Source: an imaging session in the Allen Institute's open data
# Noradrenaline axons in motor cortex burst as movements begin, while the water comes for free

This mouse was supposed to earn water by activating one neuron in its motor cortex. It collected 170 rewards in 170 completed trials, and the neuron had little to do with it. The threshold was so low that the cell's resting glow brought the water spout in. For half an hour the animal had only to wait, decide when to lick, and drink, until it lost interest.

That simple routine is informative because two parts of the brain were visible together: the cortical neurons, and the noradrenaline axons that run between them. The axons burst just as licking began and barely noticed the water. The neurons did notice it, and switched from one set of cells to another in the middle of a bout of licks. The axons also burst with brief movements during the wait, and as these grew rare the burst at the first lick stood out more and more. The one neuron that was meant to run the task fired most reliably when the mouse was slow to start.

## The circuit and the experiment

The locus coeruleus is a small brainstem nucleus that supplies the cortex with noradrenaline. Its axons are long and branch widely. Other work shows that their activity follows arousal and movement, and is coordinated across millimetres of cortex (Collins and colleagues, eLife, 2023). Cells that project to the cortex also signal outcomes that differ from expectation (Su and colleagues, Nature, 2026). Noradrenaline is therefore a candidate both for readying the cortex to act and for telling it when to learn.

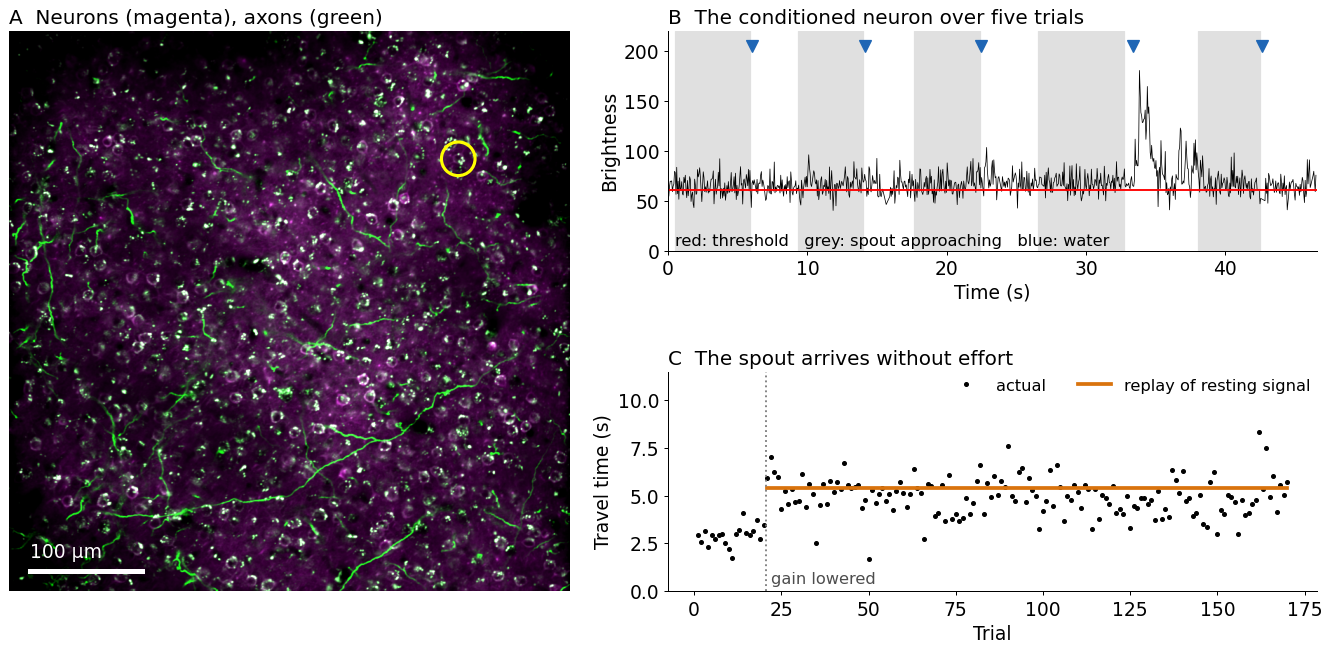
The animal was a seven-month-old, water-restricted female. Her cortical neurons, expected to be mostly excitatory in this mouse line, carried the red calcium indicator jRGECO1a. Her locus coeruleus axons carried the green indicator jGCaMP8s. A two-photon microscope watched a 500 µm square of primary motor cortex, about 200 µm deep in layer 2/3, at 19 frames a second for 29 minutes. The field held 294 active neurons and 41 measurable stretches of axon (panel A). The white specks are probably naturally fluorescent granules. They should not respond to firing, so they show what brain movement alone does to a signal.

Each trial began with the spout withdrawing and a tone. The spout then stepped toward the mouth at a speed set by the brightness of one conditioned neuron, circled in yellow. It had ten seconds to arrive, after which a lick released water. The trial ended only once the neuron had been briefly quiet. In the standard version of this task, mice learn within minutes to change that neuron's activity (Daie and colleagues, bioRxiv, 2026).

Every measurement below comes from this one session. There was no video, so a lick means a contact with the spout. The axon signal is pooled across stretches and given as an approximate percentage of their average brightness. It reports calcium, which stands in for firing; release of noradrenaline was not measured.

## The conditioned neuron did not earn the water

The neuron's signal was above threshold 74% of the time during the task, and 70% of the time during a rest period beforehand. Noise around its baseline was enough to keep the spout moving (panel B). The journey took a median of 3.0 s at first, and 5.0 s after the gain was lowered at trial 21. In a simulation of the spout, the signal recorded at rest delivered it in 5.4 s and never missed the deadline (panel C).

The cell was healthy, and produced 113 clear calcium transients, the brief brightenings that accompany bursts of spikes. Only 16 fell while the spout was approaching, against about 51 expected by chance, although the task widens this gap a little because firing shortens the approach and delays the next trial. The 15 trials that contained one were faster, at 4.3 s, so the link to the spout worked. But the cell's activity during the approach did not grow. Journeys shortened by about half a second over the session, which an upward drift of about 5% in the cell's baseline brightness probably explains.

The likely reason for the lack of learning is that there was almost nothing to gain. What the mouse did show was anticipation. On 134 of the first 136 trials she began licking before the spout had arrived, typically a second before any water. That gap separates the action from its reward.

## The axons burst as licking begins

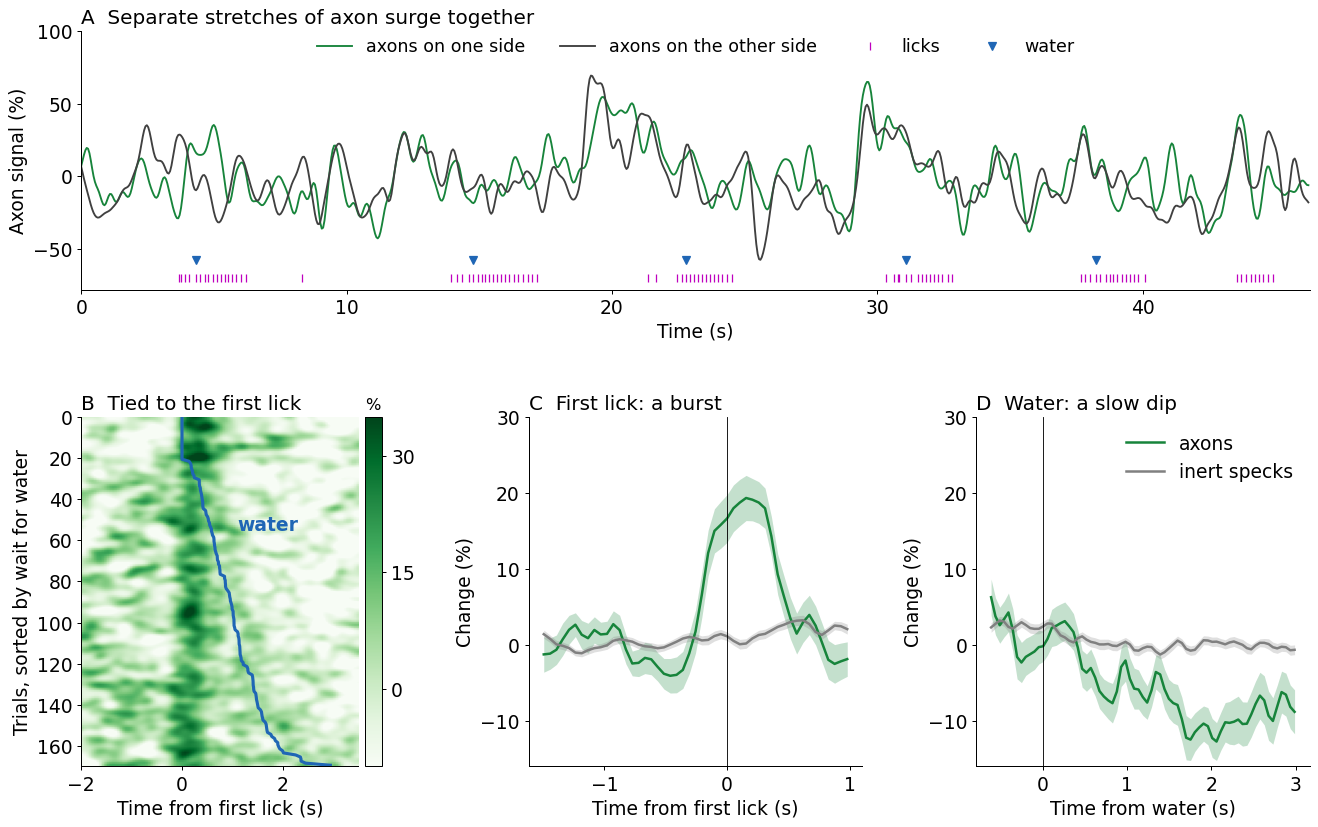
Around the first lick of a trial the axons brightened by 18 ± 1.5% (mean and standard error). The rise began about 0.2 s before the tongue touched the spout, peaked about 0.2 s after, and was largely over by 0.6 s. It stayed tied to that lick however long the water took (panel B). Although licking continued for seconds, the burst did not.

On the 76 trials with at least a second between first lick and water, the lick brought a 17% rise and the water brought 0.6 ± 1.6% (panels C and D). Allowing for the overlap between events leaves room for a brief water response of about 5%. The axons then sank, and during drinking they averaged about 6% below their level before the first lick, though no lower than when the mouse waited without moving. The start of a trial, with its tone and retreating spout, raised them by about 6%, roughly a third of the lick burst.

The burst did not need a reward to follow. On 48 occasions the mouse paused after drinking and then touched the spout again, with no more water due. The axons rose by 19 ± 3%.

Licking shakes the brain, but the inert specks changed by only 1.3% on average at the first lick, and 13 to 15 points of the 18 remained after discounting displacement of the image. Thirty of the 41 stretches brightened significantly and none dimmed significantly. The long axon crossing the bottom of the field responded only weakly. It may come from a cell with different habits, but a shift of focus could do the same, since single specks changed by up to about 15% either way.

Because the burst precedes contact, neither touch nor taste can have started it, although the tongue may already have been moving. It probably reflects an input to the locus coeruleus that accompanies the launch of an action. Recordings from the nucleus itself have shown activation on approaching food and suppression during eating (Sciolino and colleagues, Science Advances, 2022), and suppression during licking (Fan and colleagues, eNeuro, 2024). The weak response to water does not contradict a role in learning from surprises, since this water was never a surprise.

## As the mouse grows still, the burst stands out more

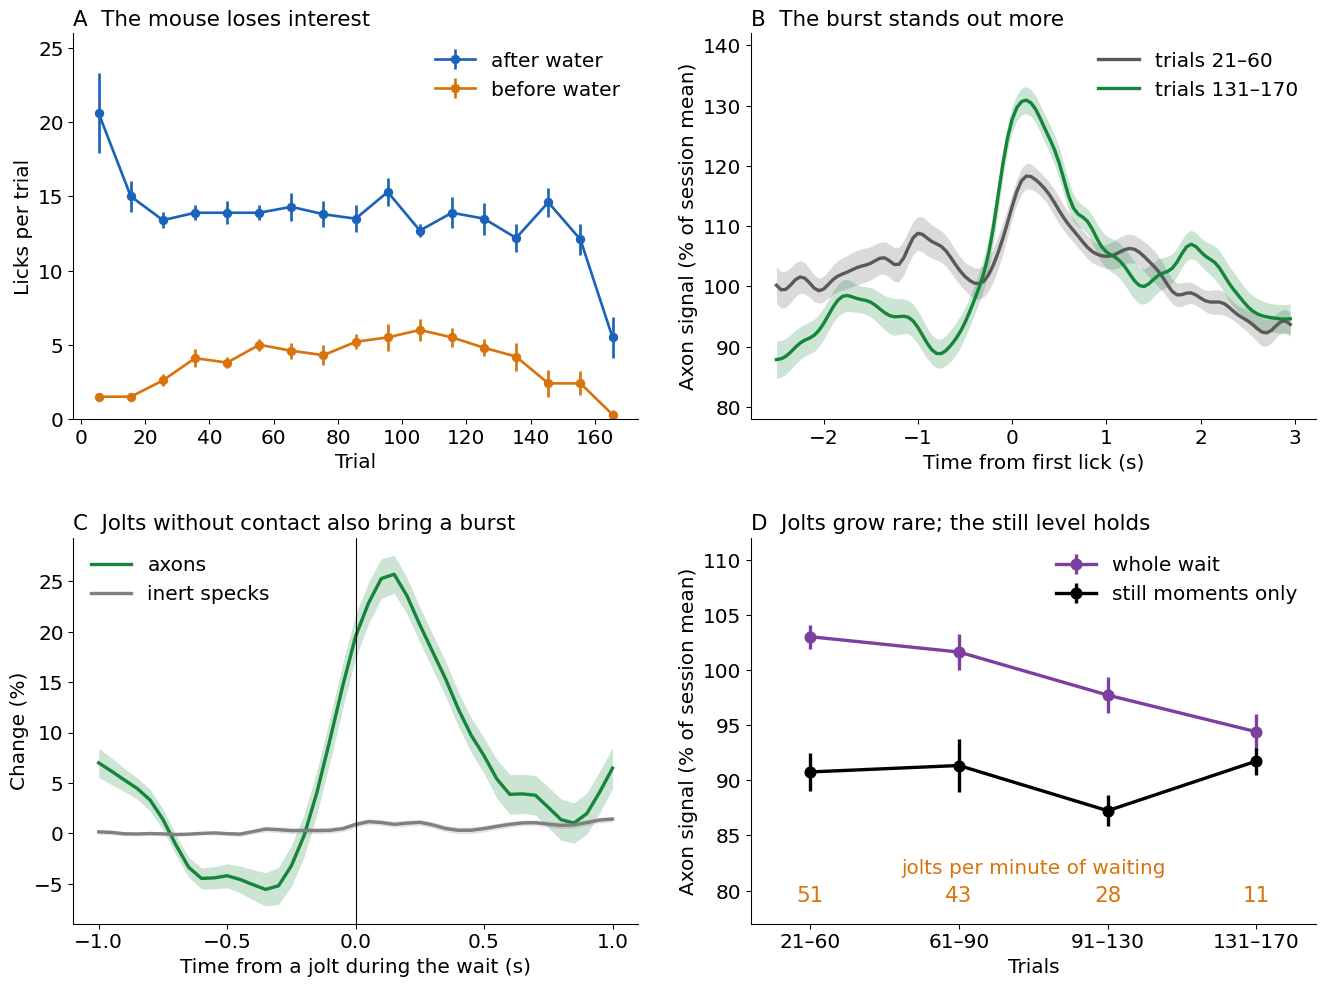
The mouse drank steadily for about 150 trials and then faltered (panel A). She licked ahead of the spout on only one of the last 12 trials, and her licks after water fell from a median of 14 to 6. On the final completed trial she left the spout untouched for 96 s. Satiety is the obvious explanation, though tiredness cannot be excluded.

One might expect the axons' burst to fade with her. It grew about threefold, from 11% in trials 21–60 to 36% in trials 131–170 (panel B), and it grew in most stretches. With the session average set at 100, the level just before the first lick dropped from 106 to 93, while the burst itself rose from 116 to 129. Slow drift may account for part of that rise, since the level during drinking also rose, from 94 to 100.

The high early background was itself made of bursts. While the eager mouse waited, her brain repeatedly jolted by about a micrometre, in the same direction as at a first lick, without any contact with the spout. These jolts were probably licks at the air or other false starts. An isolated jolt brought a 20 ± 2% rise in the axons, as large as the burst at a first lick (panel C). The specks changed by under 1%, and the axons were still bright after the brain had settled back, so the rise was not a product of shaking.

Jolts fell from 51 per minute of waiting in trials 21–60 to 11 in trials 131–170. They came shortly before first contact on 37 of the 40 early trials, and on only 5 of the 40 late ones. In the still moments between jolts, the axons sat at 91 early and 92 late (panel D). They thus showed no sign of a sustained anticipation that wore off. Early in the session the first contact was one movement in a series, and late in the session it broke a stillness.

Sciolino and colleagues found that satiety abolishes the locus coeruleus response to approaching food. Here the burst that came with each start survived, and the starts became fewer. My guess is that thirst set how often this mouse tried for the spout, while the axons reported each attempt.

## The axons surge together, with or without a lick

The first-lick burst is one surge among many. The axons surged about 20 times a minute, while trials came about six times a minute. Two sets of stretches with no visible connection, centred about 250 µm apart, rose and fell together with a correlation of 0.61 (panel A of the axon figure). Shifting one set in time never gave more than 0.07. The shared part of a surge lasted about half a second.

Tones, spout steps, first licks and water together explained only 17% of this shared fluctuation. Adding the movements betrayed by the brain's jolts raised that to about 40%. Half of the surges away from any lick coincided with a jolt, against a fifth expected by chance. With events and movements both discounted, the correlation was still 0.43. During 88 s near the end without a single lick, it was 0.62. Either many locus coeruleus cells fire together on this timescale, or a few cells supply most of the labelled branches. One imaging plane cannot tell which.

The cortex shared these moments. After task events and displacement of the image were discounted, the neurons could still predict 24% of the remaining axon fluctuation in held-out data, or 15% once the aftermath of jolts was also discounted. They did not all go the same way. Of 74 cells that preferred the waiting period, 40 were significantly quieter during surges and 9 more active. Of 86 cells that preferred licking before water, 28 were more active and 4 quieter. Each cell's link was weak, with correlations typically no more than about 0.1 in either direction.

A surge thus coincides with a small shift of the cortex from its waiting pattern toward its acting pattern. That does not show that noradrenaline causes the shift. The two signals peaked within 0.2 s of each other, too close to order with different indicators. On single trials that started from similar levels, a larger first-lick burst did not reliably go with a larger cortical response (correlation about 0.1, not significant). A common cause seems more likely. Movement is part of it, and brief rises in arousal may supply the rest.

## Cortical neurons divide one bout of licking in two

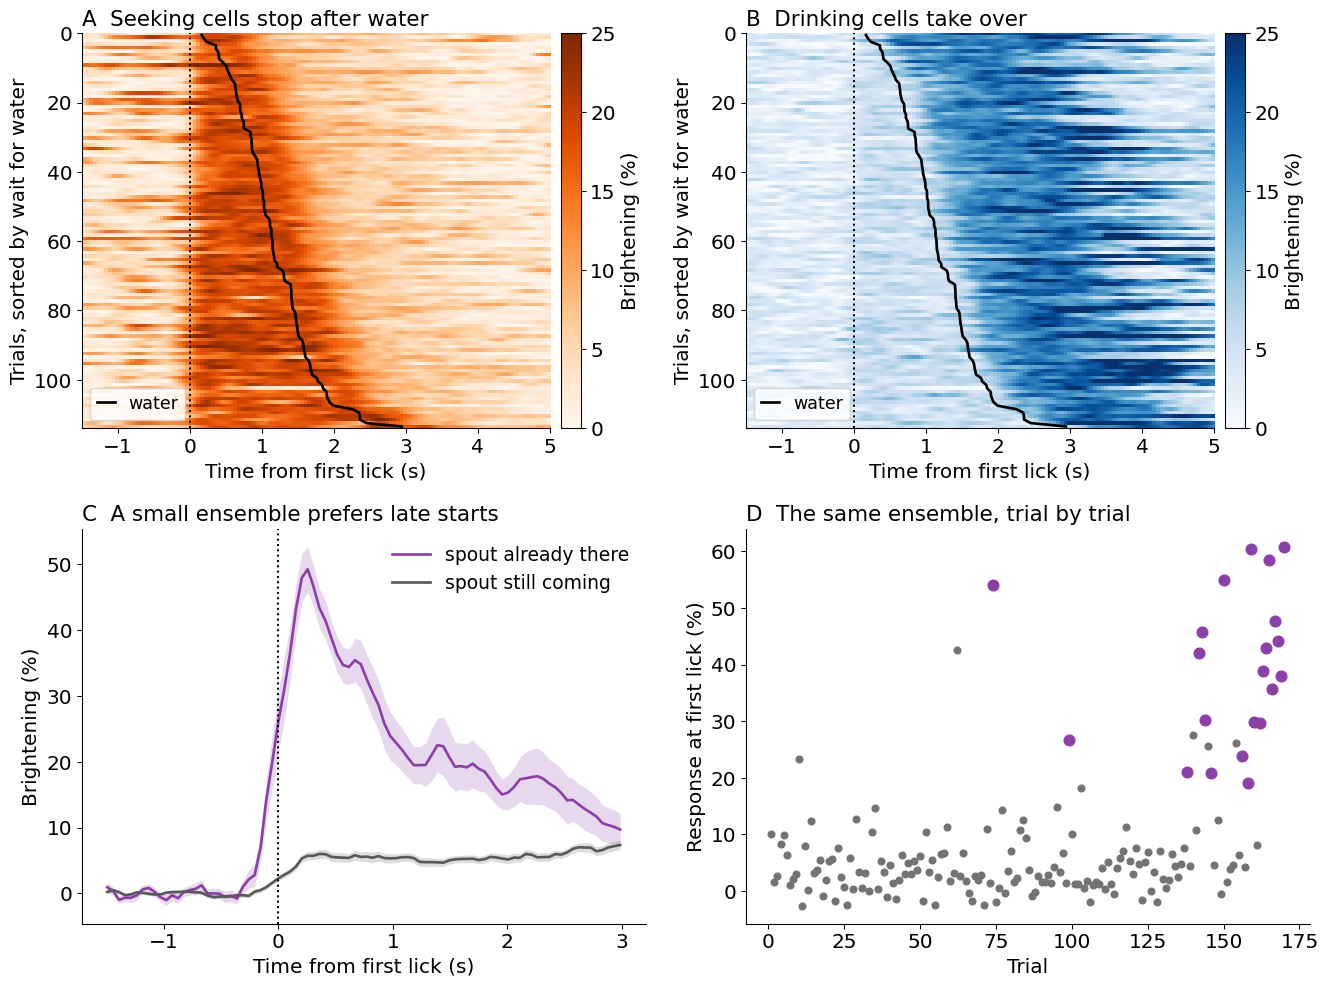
Four in five neurons, 235 of 294, distinguished the phases of a trial. Seventy-four preferred waiting, 86 preferred licking before water, 47 preferred drinking, and 28 preferred the moments before the next trial. I call the second group seeking cells. Preferences found in half the trials held in the other half for 86% of cells. Counting only large transients lowered the modulated share to 64%. The groups were intermingled, with neighbours no more alike than chance, and only seven cells were clearly excited by the start of a trial.

The seeking cells switched on with the axons, about 0.2 s before first contact. Unlike the axons, they stayed on (panel A). For waits ranging from 0.5 to 2.9 s, each extra second without water prolonged their activity by 1.0 s. They began to fall about 0.35 s after the water and were down by half at 0.7 s. The drinking cells had reached half their peak by 0.3 s (panel B).

The seeking cells were not counting licks. They shut down just as the tongue's contacts sped up, from about four a second to almost seven. They did not simply signal a dry spout either, since renewed licking after a drink drew only about a quarter of their usual response.

The probable explanation is that aiming the tongue at a distant, moving target and lapping from a near one are different motor jobs, served by different cells. Water came almost as soon as the spout reached its nearest position, so either the taste or the shorter reach could trigger the handover. The seeking cells' activity outlasts the axons' burst, and may be held up by recurrent connections or input from the thalamus, although released noradrenaline can also act for longer than the axons fire.

This orderly pattern was built from sparse events. The median neuron produced 2.1 clear transients a minute, and about 3% of cells were visibly active at any moment. A typical seeking cell gave a clear transient in only 39% of bouts. The 59 cells without a firm preference were active half as often as the rest, which may be why none showed. Single spikes were probably missed, so these rates are lower bounds.

When the mouse stopped licking at the end, seeking cells fell from their earlier 4.5 transients a minute to 1.7, and drinking cells from 4.8 to 1.6. Waiting cells held up, at 2.5 against 1.8 earlier, which argues against a general loss of signal. They stayed below the 3.5 to 4 a minute that they reached while the spout was on its way, so ignoring the spout was not quite the same state as waiting for it.

## The conditioned neuron joins an ensemble that favours late starts

Fifteen cells scattered across the field tended loosely to fire with the conditioned neuron. At an ordinary first lick, made while the spout was still coming, they brightened by only 5%, and at the water that followed by 10%. On the 21 trials when the mouse did not touch the spout until it had arrived, they brightened by 39% (panel C). The preference was graded, growing as the first lick came later in the spout's journey. The conditioned neuron itself fired at the start of 48% of the late bouts, against 7% of ordinary ones.

Most late starts came near the end, but time alone does not explain the effect (panel D). Among the last 40 trials, late starts gave 39% and ordinary starts gave 8%. Two isolated lapses in mid-session, on trials 74 and 99, also recruited the ensemble. Cells picked afresh from half of the trials showed a threefold difference in the other half.

On a late start the very first lick yields water, so these cells could have been signalling a sudden reward. However, they began to rise about 0.1 s before contact, and they also responded, more weakly, to unrewarded touches after a drink. The spout's arrival alone did nothing on the three trials when the mouse ignored it longest. They fired most when the mouse started from rest toward a spout that was already at her mouth. My guess is that this takes a different movement of the tongue, jaw or paw.

Late starts account for only about one in ten of the conditioned neuron's transients. About two-thirds came at other moments between the water and the next trial. The cell was thus active mainly after the spout had finished moving. To speed the spout, the mouse would have had to bring the cell into a different part of the trial, and free water gave her little reason to try.

## What this session adds

In this mouse, noradrenaline axons and cortical neurons started together and then carried different things. The axons gave a brief signal that a movement was beginning, whether or not it would pay, and their average level during the wait fell as the mouse moved less. The neurons held the current phase of the action for as long as it lasted. Whether the axons' burst helps to launch the cortical pattern, or merely accompanies it, would take an experiment that silences them at that moment.

